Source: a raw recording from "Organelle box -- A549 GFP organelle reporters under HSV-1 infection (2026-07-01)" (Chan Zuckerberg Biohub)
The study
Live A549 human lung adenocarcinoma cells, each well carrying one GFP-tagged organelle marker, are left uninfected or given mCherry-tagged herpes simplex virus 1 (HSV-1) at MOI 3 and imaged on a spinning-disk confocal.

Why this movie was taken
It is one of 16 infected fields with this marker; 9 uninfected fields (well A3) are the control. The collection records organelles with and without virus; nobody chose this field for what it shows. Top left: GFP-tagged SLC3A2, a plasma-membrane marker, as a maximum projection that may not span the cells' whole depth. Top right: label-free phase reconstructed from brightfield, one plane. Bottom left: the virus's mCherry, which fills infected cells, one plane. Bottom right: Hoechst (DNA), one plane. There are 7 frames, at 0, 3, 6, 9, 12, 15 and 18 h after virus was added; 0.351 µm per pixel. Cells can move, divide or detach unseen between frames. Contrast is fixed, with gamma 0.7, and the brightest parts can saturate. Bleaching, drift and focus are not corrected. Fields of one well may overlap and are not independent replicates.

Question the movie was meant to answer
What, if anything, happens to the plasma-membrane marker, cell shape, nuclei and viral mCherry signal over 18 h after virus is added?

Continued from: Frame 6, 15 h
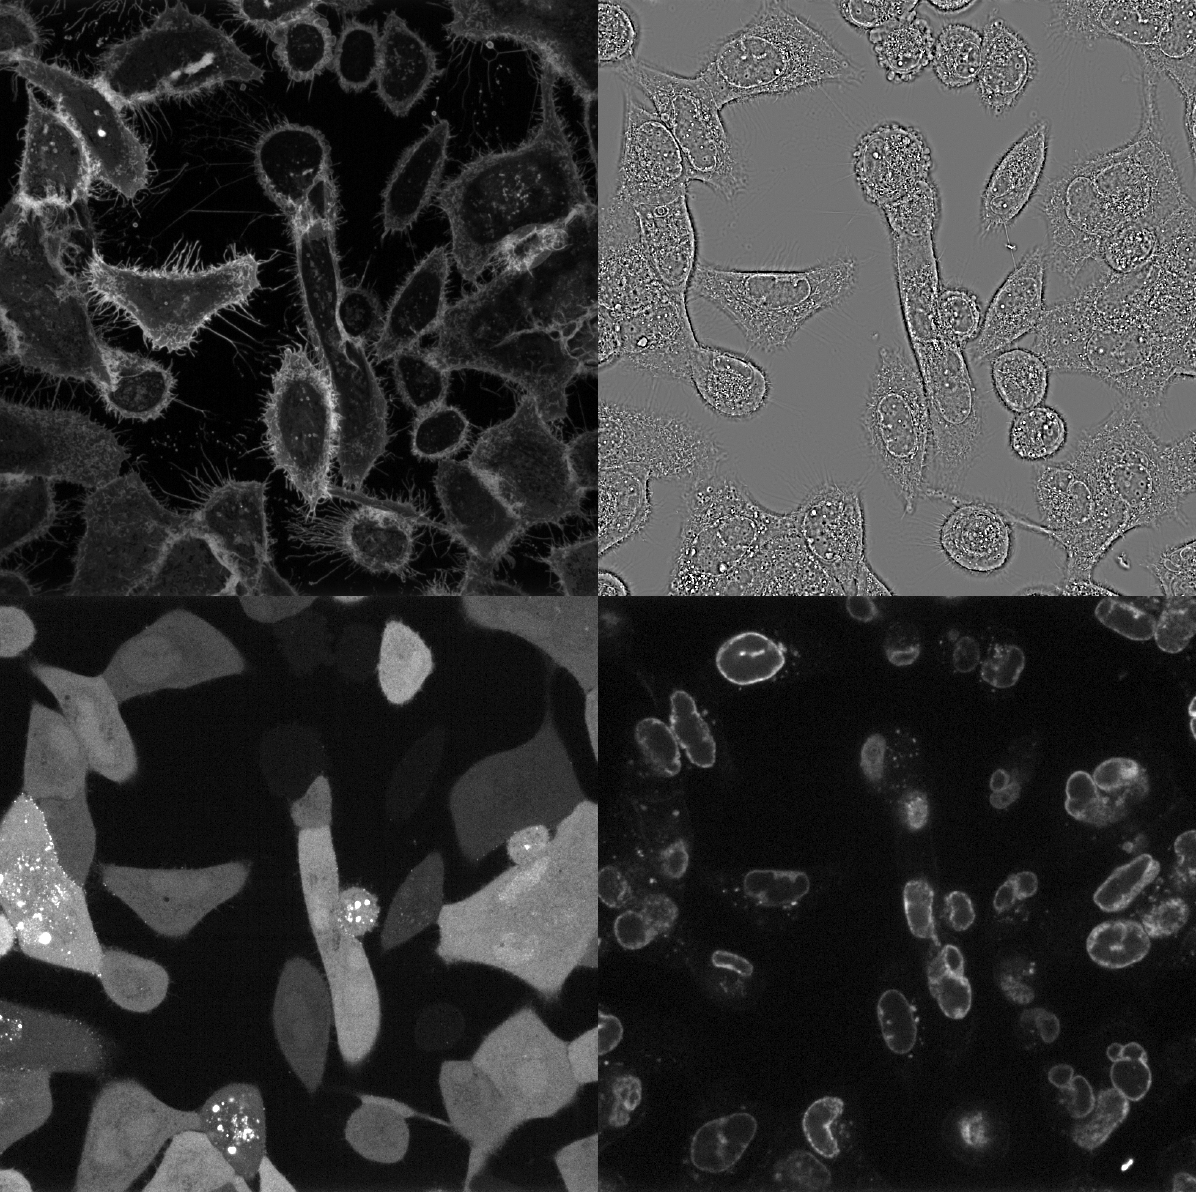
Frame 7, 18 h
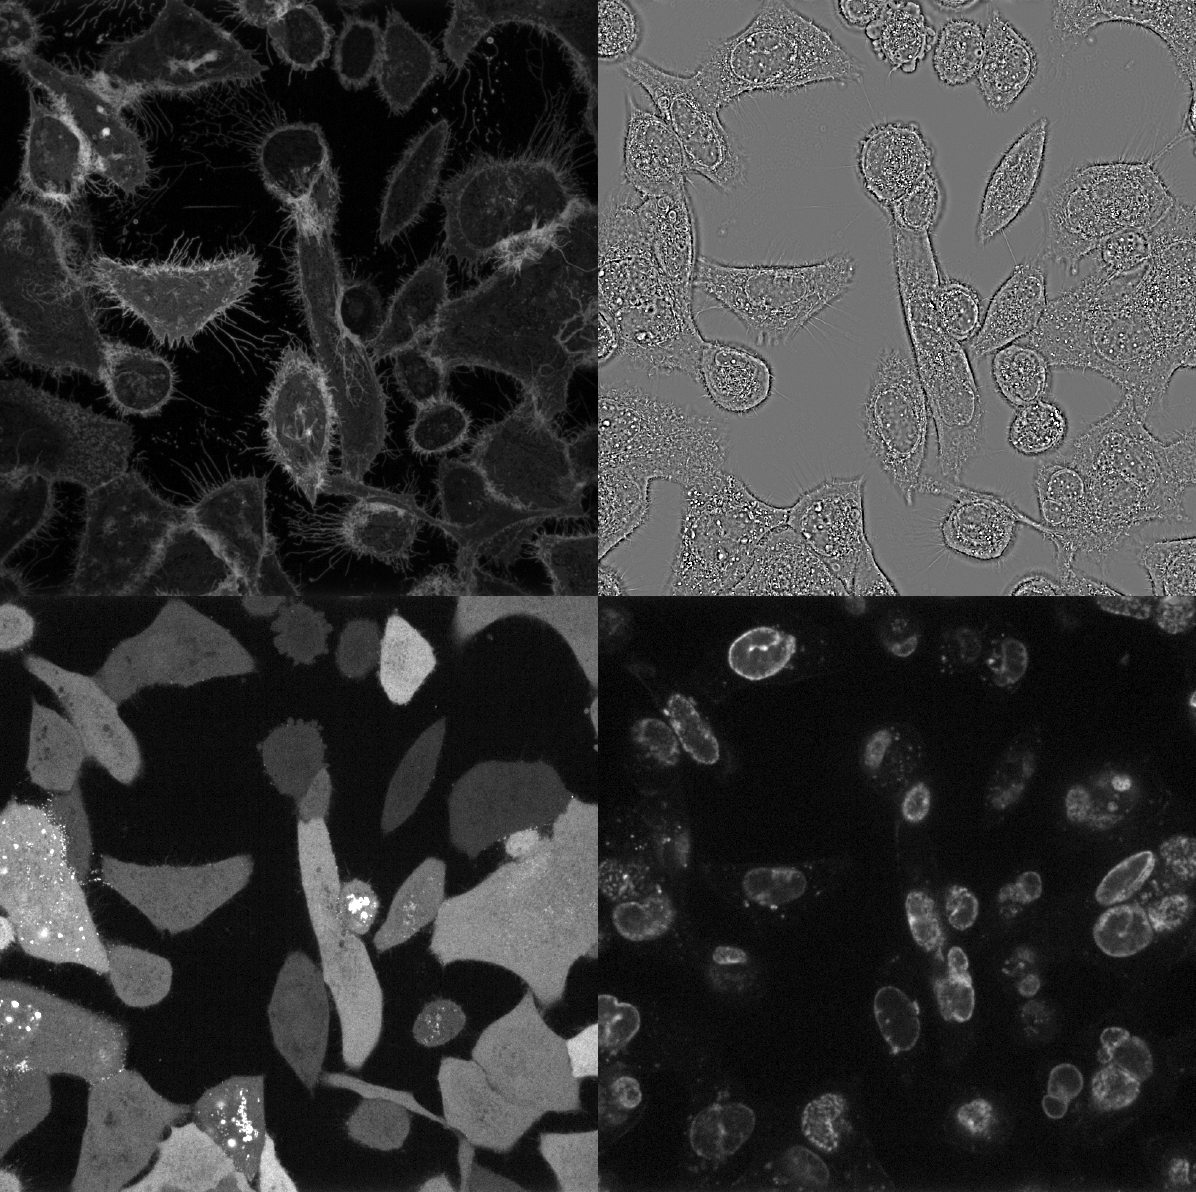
Viral expression is now levelling off in early-positive cells, such as the fused pair and the large right-hand group, and in the triangular cell, while late starters catch up. The large rounded cell above the pair, the upper right spindle and two rounded cells at the top edge all brighten, and one compact cell right of the pair rises several-fold. Nearly every cell has now expressed the reporter, although that cell's compact neighbour remains almost dark.

mCherry puncta have clustered in the small round cell beside the pair, grown brighter in the spindle to its right and appeared in the compact cell that has just switched on. Puncta that already lined the margin of the bright left cell now also dot fibres toward the triangle, so vesicle or virus-laden membrane traffic is as plausible as lysosomes.

The nuclear mCherry contrast seen at 15 h has faded, and several Hoechst rims are patchier. Late chromatin or envelope breakdown could explain both, but nuclei in two other infected fields stay hollow at 18 h, so a focus shift is at least as likely.

SLC3A2 persists on surfaces but is about a seventh dimmer than at 15 h with cell area unchanged, a fall not seen in uninfected fields. Bright streaks appear over the spindle beside the pair, probably folds or internal membrane. The upper right cell has withdrawn its long process, leaving fibres, and the large rounded cell now blebs. No cell visibly bursts. Uninfected fields remain flat and joined at 18 h apart from occasional rounded cells, some of them dividing, so most of the rounding here goes with the virus.

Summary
HSV-1 is known to express its genes and replicate in the nucleus, remodelling chromatin, cytoskeleton and membranes. At 0 to 3 h, the A549 cells formed a near-confluent sheet outlined by SLC3A2, with no detectable mCherry. By 6 h many cells had withdrawn from neighbours, leaving SLC3A2-positive fibres, and some nuclei had gained Hoechst-dark spots, while only one edge cell was clearly mCherry-positive. Retraction was greatest by 9 h, when cell cover had dropped from about 96% of the field at 3 h to 76%, where it stayed. At 9 h many cells expressed mCherry at uneven levels, and about a third of measurable nuclei were hollow or rim-like, consistent with chromatin displaced by replication compartments.

From 12 to 15 h mCherry brightened, hollow nuclei became common and neighbouring cells appeared to fuse. Some contracted cells re-spread, so shape change was partly reversible. By 18 h late starters were still catching up while several early-positive cells levelled off. Nearly all cells had switched on the reporter, although at least one compact cell stayed almost dark. SLC3A2 still covered surfaces and fibres, though more dimly, and no cell visibly burst.

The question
The movie, read beside three uninfected fields, answers most of it. Viral mCherry clearly rises, from one cell at 6 h to most by 15 and 18 h; uninfected fields stay dark. Nuclei change from textured ovals to hollow or rim-like forms, from a few at 6 h to over half of those measurable at 15 h; such forms stay rare without virus. Cells lose contacts and contract by 6 to 9 h, and some later re-spread, whereas uninfected cells stay flat and joined, keep dividing and fill their gaps (63 to 76% cover growing to 92 to 99%). Two other infected fields retract like this one. Retraction therefore goes with the virus well, although one well per condition and overlapping fields limit the comparison. SLC3A2 redistributes from bright contact ridges to separated surfaces, fibres and some streaks or puncta. Its mean signal over cells falls by about 60% here and by over half in two other infected fields, but changes by only about 15% either way without virus, so ordinary bleaching is unlikely to explain it. Less membrane overlap, limited projection depth in rounded cells and real marker loss, for example through the known HSV-1 shutoff of host mRNA (PMC7925104), remain possible and cannot be separated.

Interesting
1. Virus-driven fusion is probable. Two cells separate at 6 h share an outline and even mCherry from 9 h; two more merge at the upper right by 9 h; and at the right, an SLC3A2 border between two long cells breaks up at 12 h and is gone by 18 h, leaving several nuclei in one evenly mCherry-filled area. Confidence is moderate to high for the right-hand group and moderate for the others; even mCherry alone can mislead, because two left-edge cells matched at 9 h and then diverged. HSV-1 glycoproteins on cell surfaces are known to mediate fusion (PMC8472851). Test with two-colour cell mixing, z-stacks and fusion-defective gB virus.

2. Retraction precedes detectable mCherry and can reverse: the star-shaped cell contracts at 9 h, then re-spreads while positive. Some nuclei likewise change before the reporter is seen. The order is clear and uninfected cells do not do it, but the mechanism is uncertain: early viral genes, incoming virion proteins or secreted signals. Compare UV-inactivated-virus wells, with ICP4 staining and frequent imaging.

3. mCherry puncta enlarge or cluster in some cells, line a cell margin from 12 h and dot fibres at 18 h. They could be lysosomal reporter, aggregates or virus-laden membranes; confidence in any one is low. Test with LAMP1 and capsid or glycoprotein staining.

